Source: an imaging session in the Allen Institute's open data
# Three small groups of cortical cells divide up a flashing picture

A picture appears for a quarter of a second, the screen goes grey for half a second, and the picture returns. In the visual cortex of one well-trained mouse, each part of this cycle had its own excitatory neurons. One group fired when a particular picture appeared. A second fired when a particular picture vanished. A third was silenced by pictures and grew active as the grey wore on. Together they made up a fifth of the recorded cells, and in primary visual cortex the second and third groups favoured different depths.

The third group is the most surprising. When a picture was left out, these cells seemed to announce its absence. Yet they were also among the busiest cells during minutes of blank screen, when no picture was due. Their "omission response" looks like an escape from suppression that overshoots their usual activity.

## The circuit and the experiment

Primary visual cortex (V1) receives signals from the eye through the thalamus and exchanges them with the neighbouring lateromedial area (LM). Excitatory neurons carry these messages, under the control of local inhibitory cells. Here the excitatory cells made the calcium indicator GCaMP6f, which brightens when they fire. Responses are given as percentage changes in fluorescence. A "transient" is a single clear brightening, probably a burst of spikes.

A two-photon microscope followed 521 cells about 11 times a second: 329 in V1, at depths of 175, 275 and 375 µm, and 192 in LM, at 75, 175 and 275 µm. The 175 µm planes should lie in layer 2/3, and the 275 µm planes near its border with layer 4, the main input layer.

The mouse, a 141-day-old female, was head-fixed on a running disc. One of eight natural images flashed repeatedly, and she earned water by licking within 0.75 s of a change of image. She had seen these images in 36 earlier sessions. On 188 occasions a flash was omitted. Five minutes of grey came before and after the hour-long task, and ten repeats of a 30-second film ended the session. All measurements below come from this one session. The mechanisms are interpretations.

## 1. Appearance and disappearance belong to different cells

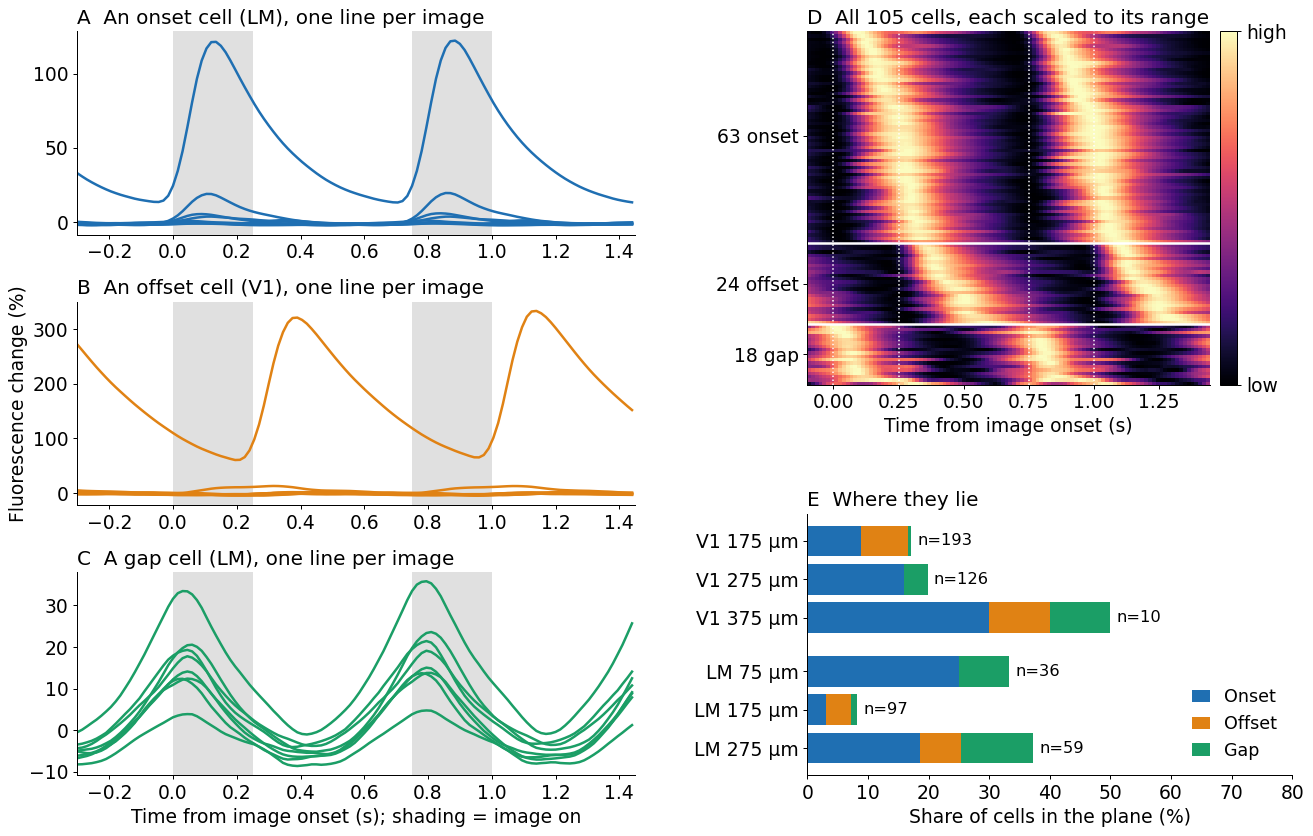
Sixty-three cells (12%) were onset cells, brightening reliably by at least 5% when an image appeared. Twenty-four (5%) were offset cells, which did so when an image vanished. Eighteen (3%) were gap cells, which brightened during omissions. These 105 cells produced two thirds of all transients during the task. Counting responses as small as 2% roughly doubles the onset and offset groups, so they may be the strong end of a continuum.

The typical onset cell was halfway to its peak about 105 ms after the image appeared (smoothing makes the plotted curves start slightly early). The typical offset cell was halfway at 340 ms, which is 90 ms after the image vanished. The similar delays suggest that disappearance is a visual event in its own right, although with only one flash length a delayed response to appearance cannot be excluded. Both groups had a median response of 15%, and the strongest offset cell rose by more than 200%.

Both were very selective. Forty-six of the 63 onset cells and 18 of the 24 offset cells responded to only one of the eight images. In independent trials, the second-best image drew a median 17% of the best response in onset cells and 8% in offset cells. While the screen was blank, the offset cells alone identified the preceding image on 86% of held-out flashes, against 14% by chance. Only four cells responded at both onset and offset, and never to the same image.

In V1 the offset cells were concentrated in the uppermost plane. They made up 15 of the 32 image-driven cells at 175 µm and none of the 20 at 275 µm, although one turned up among the ten cells at 375 µm. LM did not repeat this pattern. There, offset cells were 4 of all 97 cells at 175 µm, 4 of 59 at 275 µm and none of the 36 at 75 µm.

The simplest mechanism is contrast reversal. When a dark patch gives way to grey, that part of the retina sees a brightening, so removing an image resembles briefly showing its negative. A cell suited to the negative would ignore the image and fire at its end. Rebound from image-specific inhibition would look similar. The scarcity of such cells near the input layer of V1 hints that layer 2/3 builds or amplifies the offset signal, but that is a guess from one field per depth.

## 2. A change boosts the wider circuit far more than onset or offset cells

Onset cells responded a median of about 1.2 times as strongly to the first flash of their image as to its repeats during running, allowing for the fading glow left by the previous flash. Nearly two thirds favoured the first flash. The small loss came at once, and later repeats added little to it. The neuropil, the mesh of axons and dendrites between cell bodies, responded about three times as strongly to changes as to repeats, and cells outside the three groups gave about twice as many transients. A change therefore seems to recruit much activity beyond these few steady responders.

Offset cells showed no consistent boost. Their median ratio was about 0.9, and slightly fewer than half favoured the first flash. The direct comparison between the groups was borderline (p = 0.05), so the contrast is suggestive.

Image-specific adaptation, for example through depressing synapses, could produce the boost without any explicit comparison of pictures. Onset cells, recognised by their reliable responses to repeats, may simply be cells that adapt little. Offset cells might escape adaptation if each flash renews the inhibition from which they rebound. Both groups would then keep a fairly steady record of the image, while the wider circuit emphasises what is new.

## 3. Gap cells are spontaneously active cells that images suppress

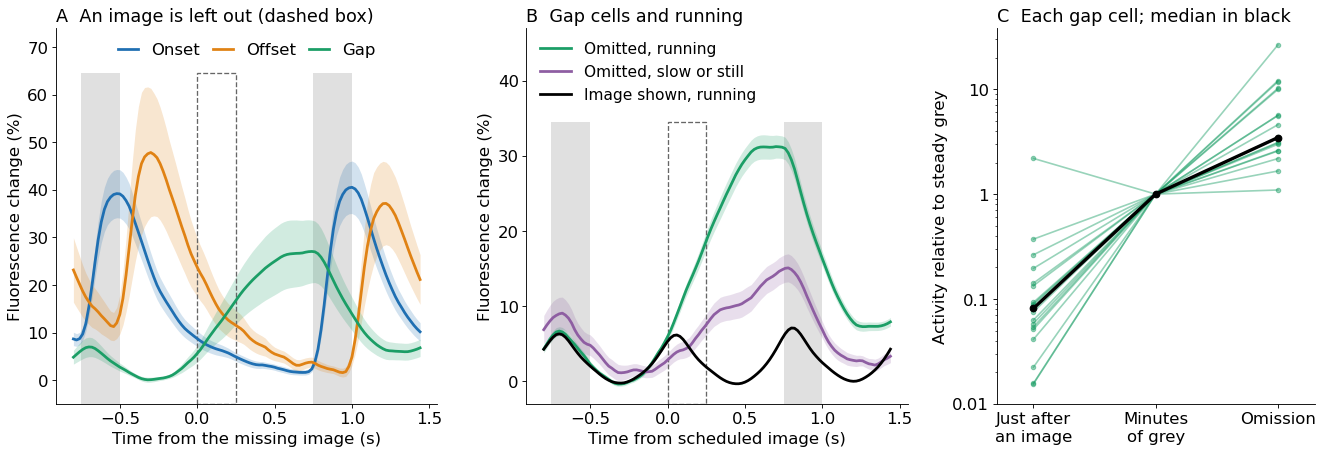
When a flash was omitted, no onset or offset cell gave its usual response, even if the missing image was its favourite. These cells did not fill in the expected picture. Gap cells instead climbed through the blank, by a median 11% and in the strongest cell by 96%. The effect was repeatable: all 16 cells picked out on half of the omissions responded on the other half. Single cells were nonetheless erratic, typically giving a clear transient on one omission in six.

Two observations suggest that this is not simply a report of a missing picture. First, the climb began before anything was missing. Thirteen of the 18 cells were already rising ahead of ordinary flashes. The group's fluorescence turned upward about 300 ms before the next image was due and turned down about 60 ms after it arrived. An omission let the same climb continue. The ordinary climb varied with the preceding image in over half of the cells, although across the far fewer omissions such a dependence was clear in only two.

Second, these cells needed no sequence of images at all, and were active before the task began. During the long grey periods they gave a median 3.7 transients a minute, against 0.1 for all other cells. Fourteen of the 18 ranked in the most active tenth of the population. Images shut this activity down. From 0.2 to 0.45 s after a flash began, their estimated firing was a median 8% of its level in steady grey, and it was below that level in 17 of the 18.

Simple recovery explains only part of the response, however. During omissions all 18 cells exceeded their steady-grey activity, by a median factor of 3.5, and the overshoot remained when only running periods were compared. The other cells in the most active tenth were also quietened during the flashes, yet almost none climbed during omissions. The overshoot could be a rebound from inhibition or a learned expectation. Because the flash rhythm never varied, this session cannot separate the two.

Gap cells largely avoided the depth that held most offset cells. They were 12 of 185 cells at 275 µm and 2 of 290 at 175 µm (p = 0.0004), with the same bias in both areas. They were just as common at 75 µm in LM (3 of 36), so they were not simply deep cells. Three LM cells at 275 µm supplied 55% of the group's summed response.

Other work on this task provides context. Electrode recordings showed visual cortical firing ramping through omissions without a break at the expected time (Nitzan and Buzsáki, 2025). An imaging survey, which may include this session, found little average omission response in excitatory cells except at middle depths of LM (Najafi and colleagues, 2025). The present session shows that a handful of cells can carry such a signal.

## 4. The gap signal depends on what the mouse is doing

The median gap cell rose by 13% when an omission came during fast running, and by 2% when the mouse was slow or still. Sixteen of the 18 cells were stronger during running. Nearly every slow period involved licking, and the contrast shrank to 14% against 6% when the seconds after rewards were set aside. One superficial LM cell did the opposite, responding six times as strongly when the mouse was slow.

Movement did not itself produce the climb. Mean speed was 36 cm/s before an omission and 35 cm/s during it, and the brain shifted sideways by less than a third of a micrometre on average. The surrounding neuropil rose by at most about 3%. Behavioural state appears to set the gain, as it did for onset cells, whose responses at rest were 58% of those during running.

Gap cells in V1 and LM also waxed and waned together from one omission to the next, with a correlation of 0.38. This fell to 0.15 after allowing for running, pupil size and other measured variables, so common state explains much of their coordination.

A known inhibitory circuit could do this. VIP interneurons inhibit somatostatin interneurons and thereby release excitatory cells. VIP activity is closely tied to running (Millman and colleagues, 2020). In this task VIP cells are suppressed by familiar images and ramp up during omissions (Garrett and colleagues, 2020). Gap cells may be the few excitatory neurons that both have a standing drive and are strongly released by this circuit. This is a hypothesis, since no interneurons were labelled. There was no sign that the gap signal prepared other cells: at a given running speed, stronger gap activity did not predict a stronger onset response to the next image.

## 5. Cells driven by the same image fluctuate weakly together

Onset cells preferring the same image shared a small part of their flash-to-flash variation. Their mean correlation was 0.08, or 0.05 after allowing for running, pupil, gaze, brain motion and slow drift. It depended strongly on how hard the image drove them, rising from 0.02 in the weakest pairs to 0.11 in the strongest. Cells with different favourites were nearly uncorrelated overall, but when one image drove both they fell only about 0.02 short of equally driven same-image pairs. In steady grey, when onset cells rarely fired, a shared favourite made no difference.

Distance mattered little. Beyond immediate neighbours, same-image pairs correlated at 0.06 whether they lay within 100 µm of each other across the cortex or more than 200 µm apart. Pairs spanning V1 and LM still reached 0.04, above all of 1,000 time-shifted controls. These pairs were in separate fields of view, so they cannot be one cell seen twice. Onset and offset cells tuned to the same image were more loosely coupled, at 0.02.

Preferences did not cluster either. Cells within 100 µm shared a favourite image 15% of the time, against 14% by chance. Each image thus engages a scattered, weakly coupled set of cells that spans both areas. Similarly responding neurons are known to connect preferentially within and between visual areas (Ding and colleagues, 2025), but shared input or a common fluctuation in gain could give the same result.

## 6. Cortex registers the changes that the mouse misses

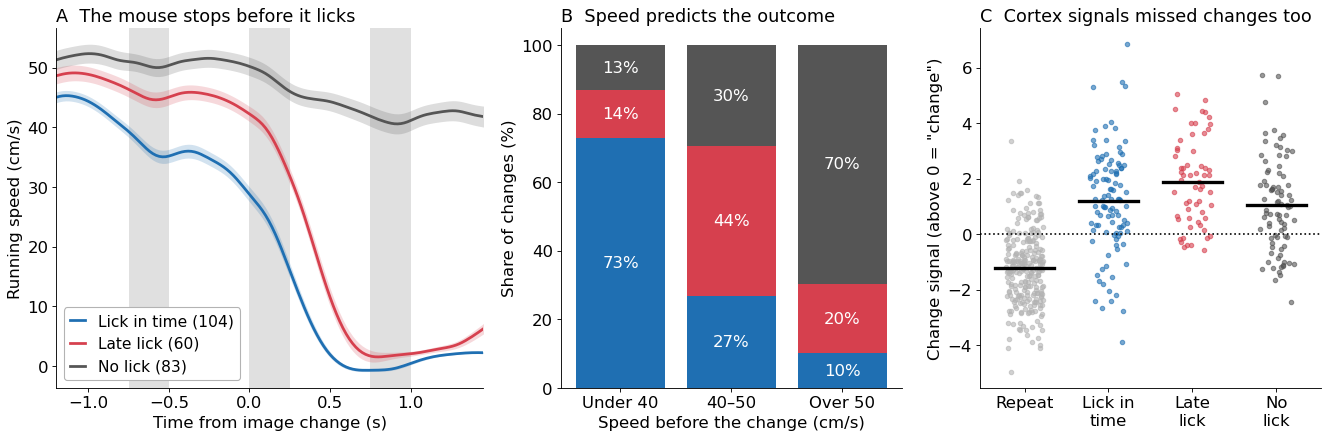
The mouse licked in time for only 104 of 247 changes (42%), and also licked on 8 of 33 sham trials with no change (24%). That might suggest a weak visual signal, but her running points elsewhere. She ran for 81% of the task, at a median speed over the hour of 39 cm/s, and came almost to a halt before licking. She ran and stopped in a cycle of about seven seconds, which carried on into the grey period after the task ended.

Her speed just before a change strongly predicted the outcome. She caught 73% of changes that arrived below 40 cm/s and 10% of those above 50 cm/s. Slowing also marked a readiness to guess: ordinary repeats drew a lick 31% of the time at the lower speeds and almost never at the higher ones.

Many misses were late answers. On 60 of the 143 she licked within 1.5 s, typically at 0.86 s, just after the deadline. Repeats at matched speeds were followed by such a late lick only 14% of the time.

The cortical population distinguished changes from repeats about equally well whatever the score. A readout of the first 300 ms of activity, tested on held-out trials, reported a change on 79% of hits and 76% of misses, against 17% of repeats. Onset cells responded no more strongly on hits.

The signal was not wholly unrelated to behaviour. Among misses, a larger change signal went with harder braking (correlation 0.30), and the signal was strongest on late-lick trials. That link was weaker in the first 150 ms, so it could partly reflect the braking itself. The likeliest reading is that V1 and LM usually delivered the evidence, and that success depended mainly on whether the mouse was ready and able to stop in time.

## 7. A film wakes the quiet majority

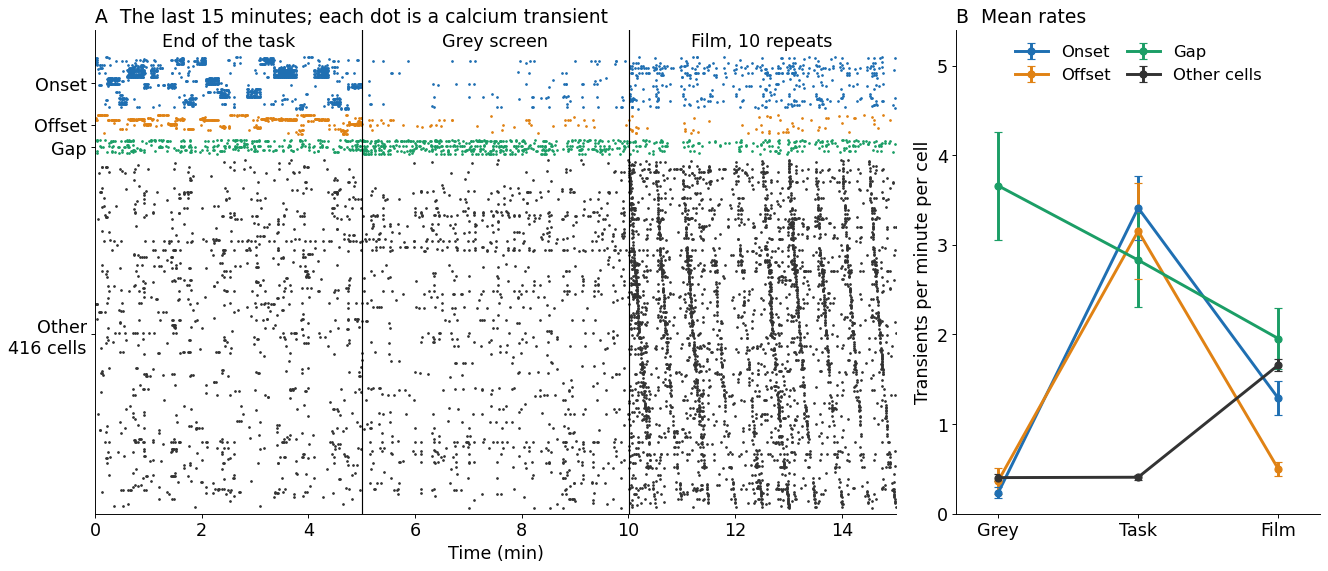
The other 416 cells, those without strong task responses, were no more active during the task than in front of a blank screen, averaging 0.41 and 0.40 transients a minute. They were not blind to the images. Their pooled estimated firing identified the image on about 40% of flashes, and their fluorescence, which may include stray neuropil signal, on 84%. But the film quadrupled their rate to 1.66 a minute, and 138 of them fired reliably at particular moments in it. The diagonal streaks in the figure are these cells, ordered by their preferred moment. Across the whole population, 48% of cells gave a transient in a typical 30 seconds of film, against 19% in 30 seconds of task.

Running does not explain this, because the quiet cells reached 1.39 transients a minute during the film even while the mouse stood still. Cells are found by their activity, which could favour those that fire only in the film. However, the 195 quiet cells with plenty of earlier transients also more than doubled their rate.

All three small groups went the other way, as cells picked for their task responses might. Onset cells fell from 3.4 to 1.3 transients a minute and offset cells from 3.2 to 0.5. Only 2 of the 24 offset cells followed the film reliably, compared with 30% of onset cells. This may reflect a preference for abrupt disappearance, which continuous footage rarely supplies.

The sparseness during the task therefore says as much about the stimulus as about the cells. A moving film offers far more features than eight still pictures, and long familiarity is known to reduce the share of excitatory cells that respond to images (Garrett and colleagues, 2020). Both probably contribute. Under this narrow, overlearned diet of pictures, most cells rarely fired strongly, while three small groups reported what had just appeared, what had just gone, and that the screen had stayed empty.

